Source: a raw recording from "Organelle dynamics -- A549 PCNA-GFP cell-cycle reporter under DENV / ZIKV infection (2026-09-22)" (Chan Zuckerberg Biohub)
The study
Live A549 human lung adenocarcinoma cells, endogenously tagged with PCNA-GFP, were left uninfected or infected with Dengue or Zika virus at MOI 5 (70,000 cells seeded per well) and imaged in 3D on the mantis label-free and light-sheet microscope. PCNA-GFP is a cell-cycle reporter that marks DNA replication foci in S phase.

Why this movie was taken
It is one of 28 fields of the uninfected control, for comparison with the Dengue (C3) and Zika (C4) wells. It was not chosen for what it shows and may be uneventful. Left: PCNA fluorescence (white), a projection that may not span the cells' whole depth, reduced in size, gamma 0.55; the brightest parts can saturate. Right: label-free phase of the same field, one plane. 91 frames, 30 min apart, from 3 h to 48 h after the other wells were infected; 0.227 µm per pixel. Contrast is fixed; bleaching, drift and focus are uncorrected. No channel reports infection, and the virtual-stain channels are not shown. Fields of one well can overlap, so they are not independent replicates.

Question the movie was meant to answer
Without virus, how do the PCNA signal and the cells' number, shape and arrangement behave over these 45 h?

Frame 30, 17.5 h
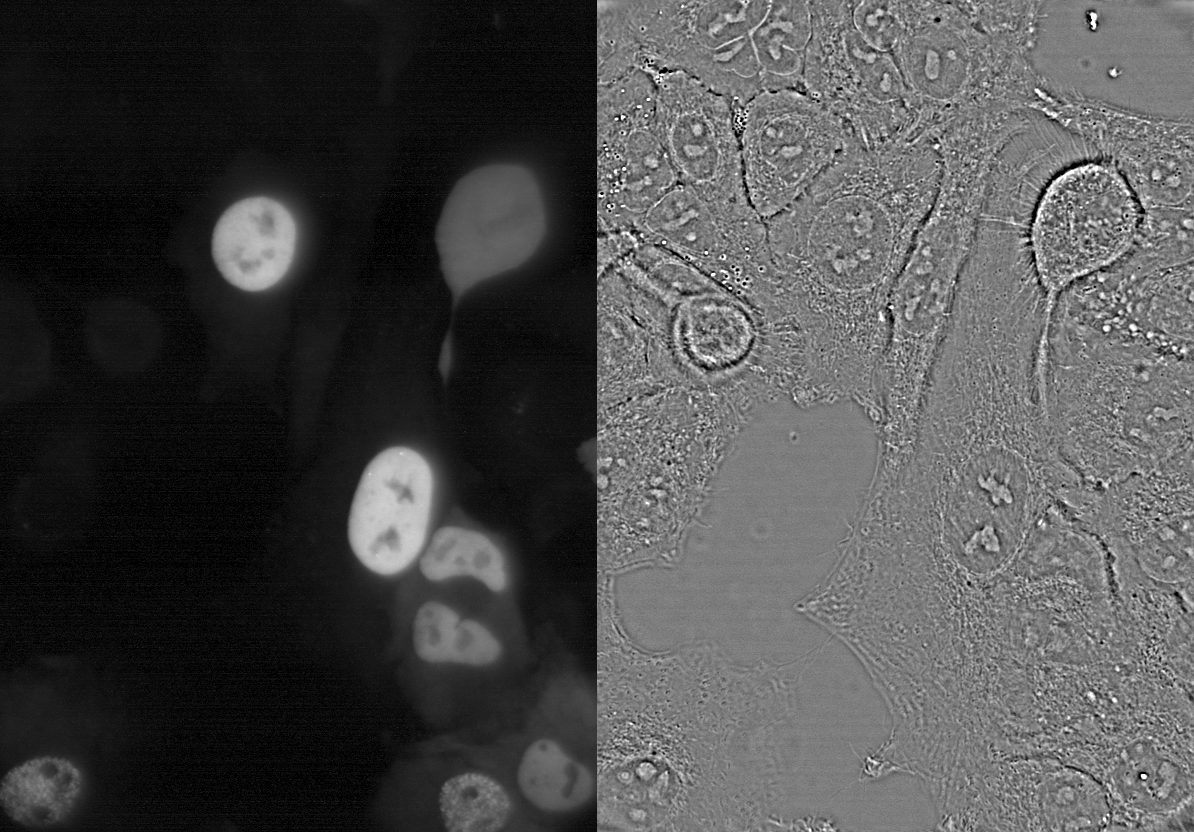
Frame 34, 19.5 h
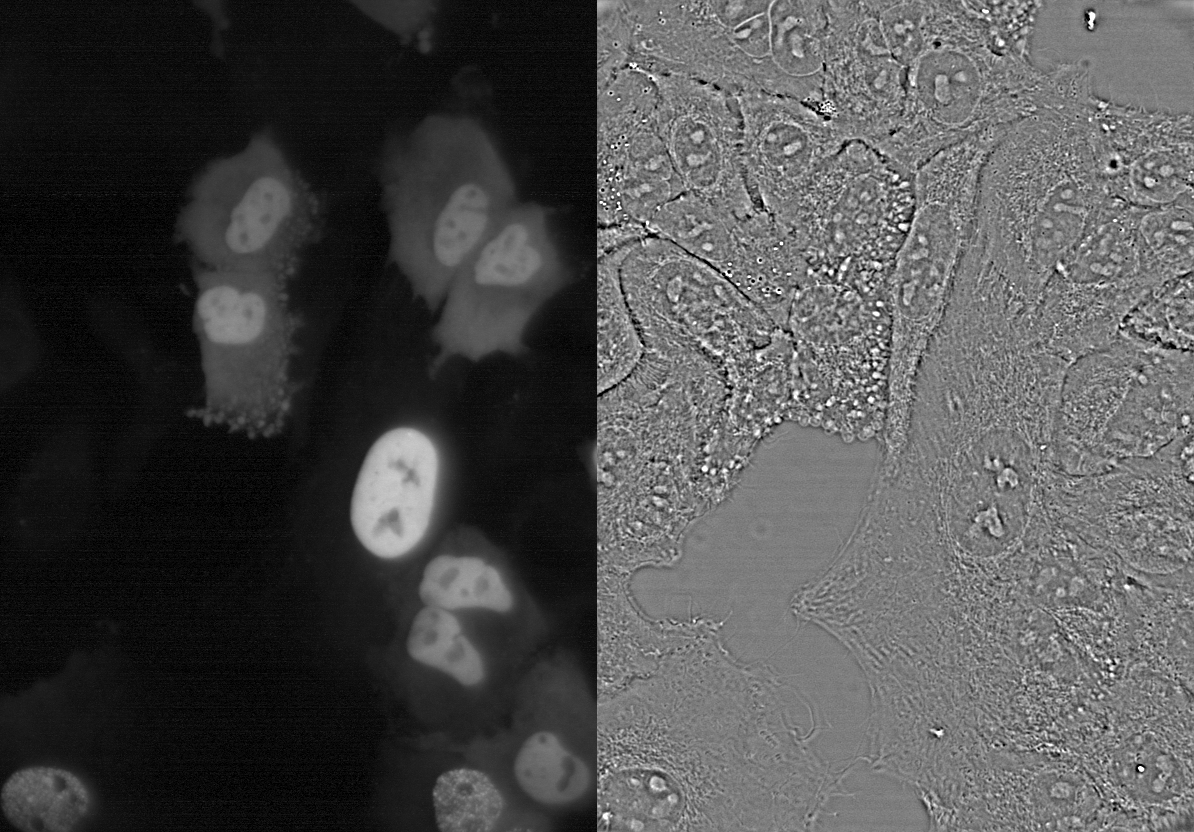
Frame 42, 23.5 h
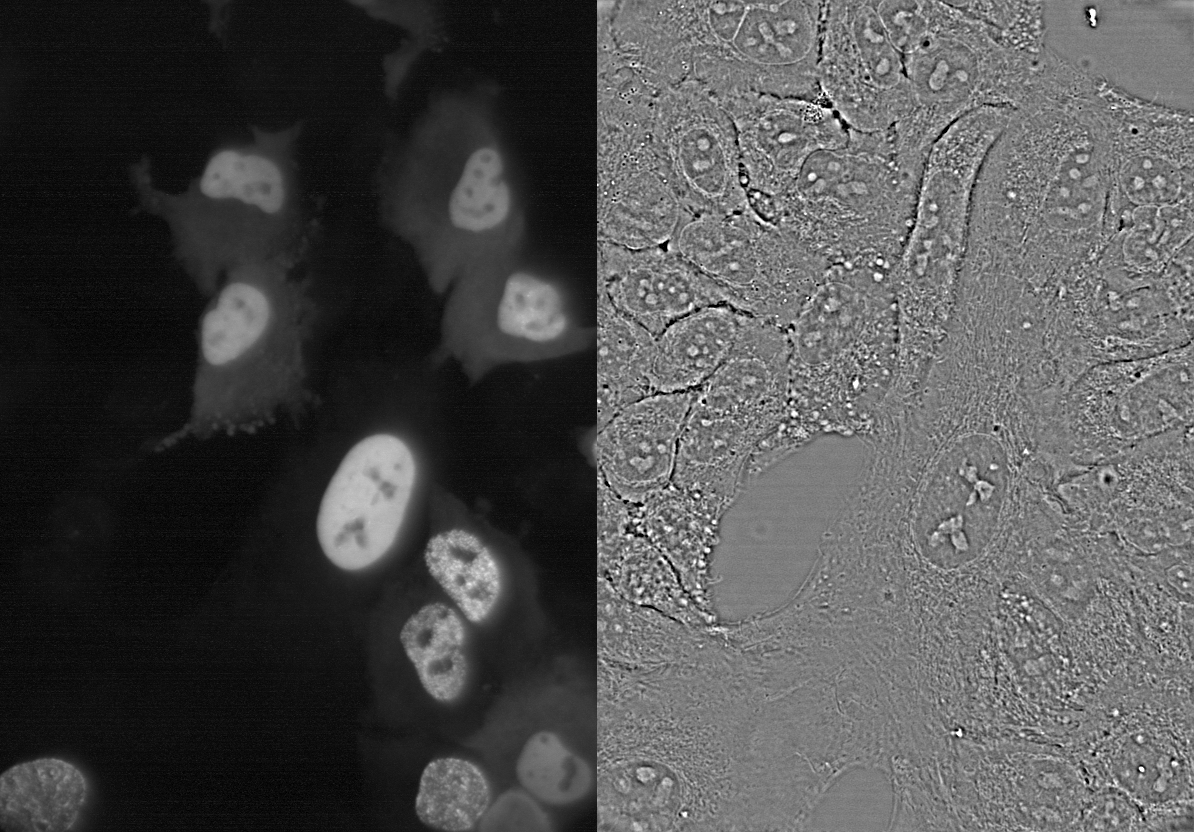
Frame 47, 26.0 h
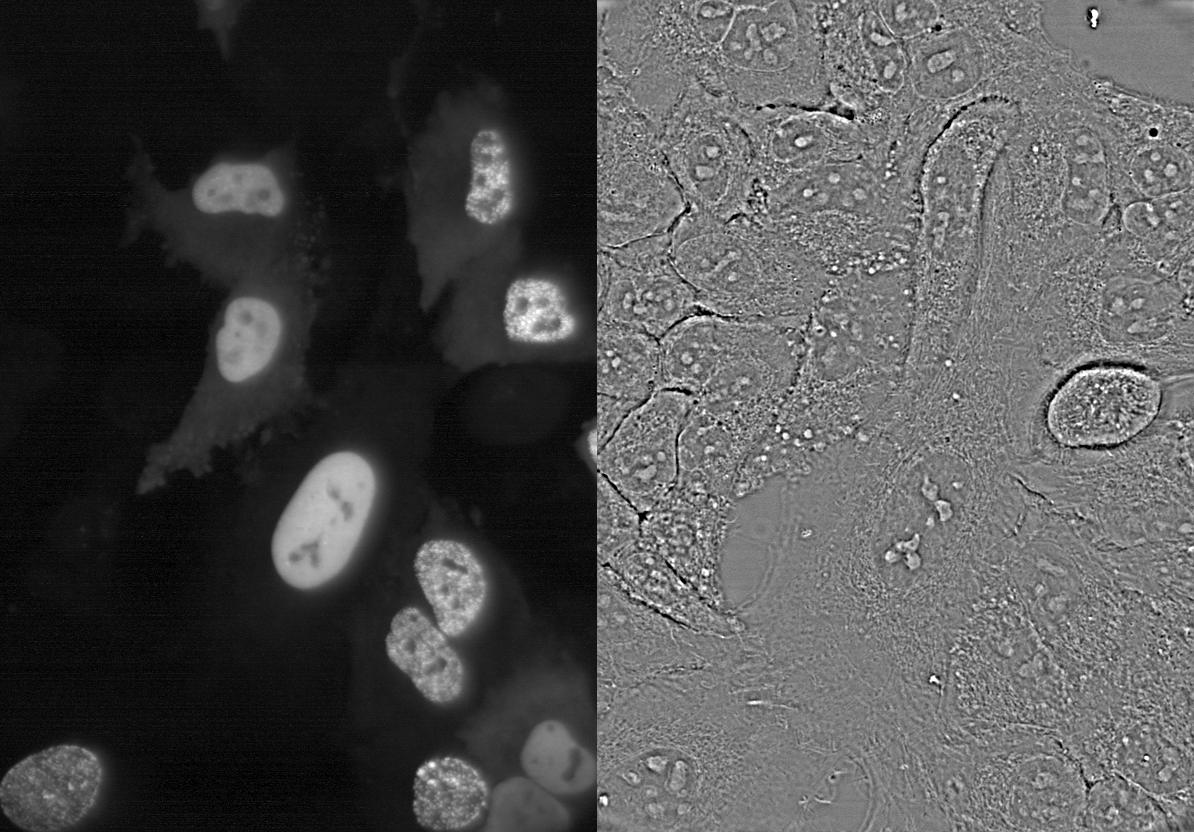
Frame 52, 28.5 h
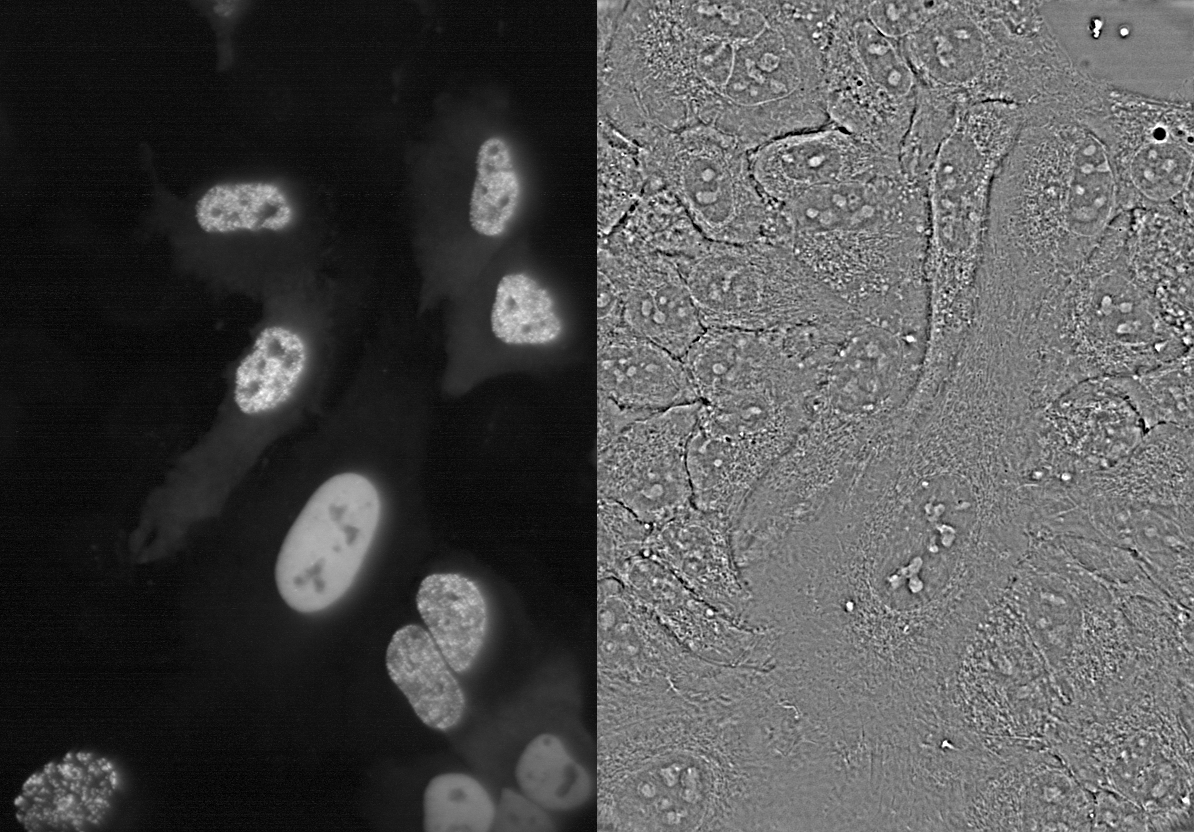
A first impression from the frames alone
A nucleus that completes bulk S phase, never divides in 33 h, keeps enlarging, then starts losing PCNA about 21 h into the arrest. Its coarse foci vanish by 15 h, as in the two neighbours that divide by 18-18.5 h, but this nucleus stays smooth and whole to 48 h. Its outline grows by about half. PCNA holds steady to about 36 h, then falls by more than half. Neighbouring S and G2 nuclei become bright over the same hours, so bleaching or a field-wide loss of focus is unlikely. The delay suggests two steps: a stop after replication, then a later switch such as mitosis skipping into a tetraploid G1-like state, or senescence. Growth alone could dilute PCNA by roughly a third, so some net loss seems needed. The link to cycle exit is inference. The arrest arises without virus, so the infected wells need this background rate.

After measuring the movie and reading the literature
Uninfected lung cancer cell stops after copying DNA
In an uninfected culture, one lung cancer cell finished copying its DNA but did not divide in the remaining 33 hours of filming, while its nucleus enlarged and, in the last 12 hours, lost more than half of its projected signal for the replication protein PCNA, for reasons this movie cannot show.

Untested first: no 3D sum, no non-replicating bleaching reference for 36-48 h, and no marker of DNA content, cyclin B1 or p21. Cause and mechanism are therefore open.

What is seen is one uninfected cell that completes DNA replication and then does not divide. Its late-S foci are gone by 15 h, and it remains one smooth nucleus to 48 h. It is 1 of 8 automated S-exit candidates in this movie; the other 7 stay smooth only 1.5-4.5 h, and 6 visibly divide (a check and the overview frames). The nucleus grows from 423 to 607 µm².

The PCNA part holds only in part. Mean intensity was not steady: it fell by about a third from 15 to 36 h as the nucleus spread. The area-summed signal was roughly kept (234 to 222), with a 15% dip near 28 h that recovered, then fell to 91 by 48 h while area rose 5%. The sharp start is partly instrumental: nuclei in all four control fields dropped together at 36-37.5 h, and this one (0.77) fell little more than its most affected neighbour (0.79). After dividing out shared fluctuations the best break is still 36.0 h. One smooth nucleus in another field also lost 16% from 37.5 to 41 h.

The projection could have contributed. It may not span the cell's depth, nucleoli darken from 30 to 40 h, and edges widen slightly at 28 and 48 h. Flattening or an axial shift is not excluded. Bleaching is not excluded either: neighbours make new PCNA, and the early plateau could be synthesis balancing bleaching.

A second nucleus, in C_2_0010, finished S at about 4.5 h, enlarged and did not divide to 48 h. Its concentration fell early as it grew; its sum fell later through a gappy track, without a break at 36 h. So arrest with enlargement has two examples, both in one well, and the two-step pattern has one. With 40 automated candidates, known misses and unresolved fates, no rate can be given. One Dengue field with three candidates allows no comparison.

Withdrawal from the cycle after replication is the likeliest reading (about 60%). The nearest paper opened, PMC5464964, shows tagged endogenous PCNA declining when cells exit the cycle under starvation; PMC12871375 and PMC10338338 show exit from G2 into a resting state after drugs or signal loss. What is left as new is an untreated A549 example and one unreplicated late drop. Counts in the infected wells should allow for such cells in the control, and shared intensity steps should be removed first.

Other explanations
1. Lasting G2 arrest, cyclin B1 still high, about 15%. For: no marker excludes it. Against: PCNA plateaus in ordinary G2 (PMC11311332), but that is cycling HeLa, not long arrest.
2. Projection, focus, axial shift or instrument as the main cause of the late fall, about 15%. For: shared drop at 36-37.5 h, an earlier dip that recovered, darker nucleoli, slightly wider edges at the end. Against: the break remains after the shared correction, and neighbours recover. Only 3D data can settle it.
3. Bleaching as the main cause, about 10%. Bright neighbours do not exclude it, since they make new PCNA. Near-constant sums at 15-24 h under the same exposure argue against it only if synthesis was low then; synthesis could have balanced bleaching and later stopped.
4. Dilution by growth: accounts for most of the fall in mean before 36 h (area +37%); cannot account for the later fall in-plane (area +5%).
5. Missed mitosis: very unlikely; one nucleus is tracked in every frame.
6. Export: no rise in the nearby ring; distant cytoplasm not measured.

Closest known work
Nearest: PMC5464964 (passages opened). Endogenous mRuby-PCNA declines gradually over 48 h of serum starvation and is an early marker of exit; also reduced by contact inhibition, but not in HeLa. Same: tagged native PCNA lost on exit. Differs: induced quiescence, not a spontaneous arrest after S in A549.
PMC12871375 (preprint, passages opened): live PCNA and CDK sensors show G2 exit to polyploid G0 under talazoparib or doxorubicin; the Movie S1 caption says nuclear PCNA intensity is plotted. Differs: drug trigger, breast cancer cells.
PMC10338338 (passages opened): exit from G2 to a 4N G0-like state after loss of mitogen signalling or CDK4/6 activity. Differs: trigger and readout.
PMC12316910 (passages opened): G2 damage causes p53/p21-dependent mitosis bypass in RPE1. Differs: damage.
PMC5418196 (passages opened): p21-dependent senescence from G2 after damage. Differs: damage; PCNA loss is not the readout in what I read.
PMC11311332 (passages opened): PCNA plateaus in G2 in cycling HeLa.
Not opened, abstracts only: PMC8703172 (spontaneous quiescence, prostate cancer), PMC6156224 (G2 withdrawal after breaks), PMC6199859 (drug-induced giant A549 cells).
Left as new: only an untreated A549 example, plus one unreplicated late PCNA drop.

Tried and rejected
Shared instrument dip as the whole effect: not supported, break still 36.0 h after correction. The correction uses mostly growing nuclei and removes steps, not slow bleaching.
Defocus: the first edge measure returned no values; the second found only small changes.
Bright neighbours as proof against bleaching: rejected as an argument.
C_2_0010 nucleus: first track wandered; the edge-fitted one has gaps and includes surrounding cytoplasm. Area 172 to 338 µm², mean 489 to 139, sum 82 at 8 h, 93 at 34.5 h, 66 at 45.5 h and 46 at 47.5 h; the last drop comes with a fall in its cytoplasm (62 to 40), so depth or segmentation may cause it.
Automated S-exit search: 40 candidates in five control fields, with known misses, edge and tracking errors and cells cut off by the end. Long hits of 8-22 h in C_2_0008, C_2_0030 and C_2_0141 were not individually resolved; the 6.5 h case in C_2_0141 divided and a 7.5 h one is censored. A C_2_0008 nucleus smooth from frame 1 has unknown history.
Not run, because the call allowance was nearly used up: individual checking of all 40 fates and a non-replicating reference for 36-48 h.

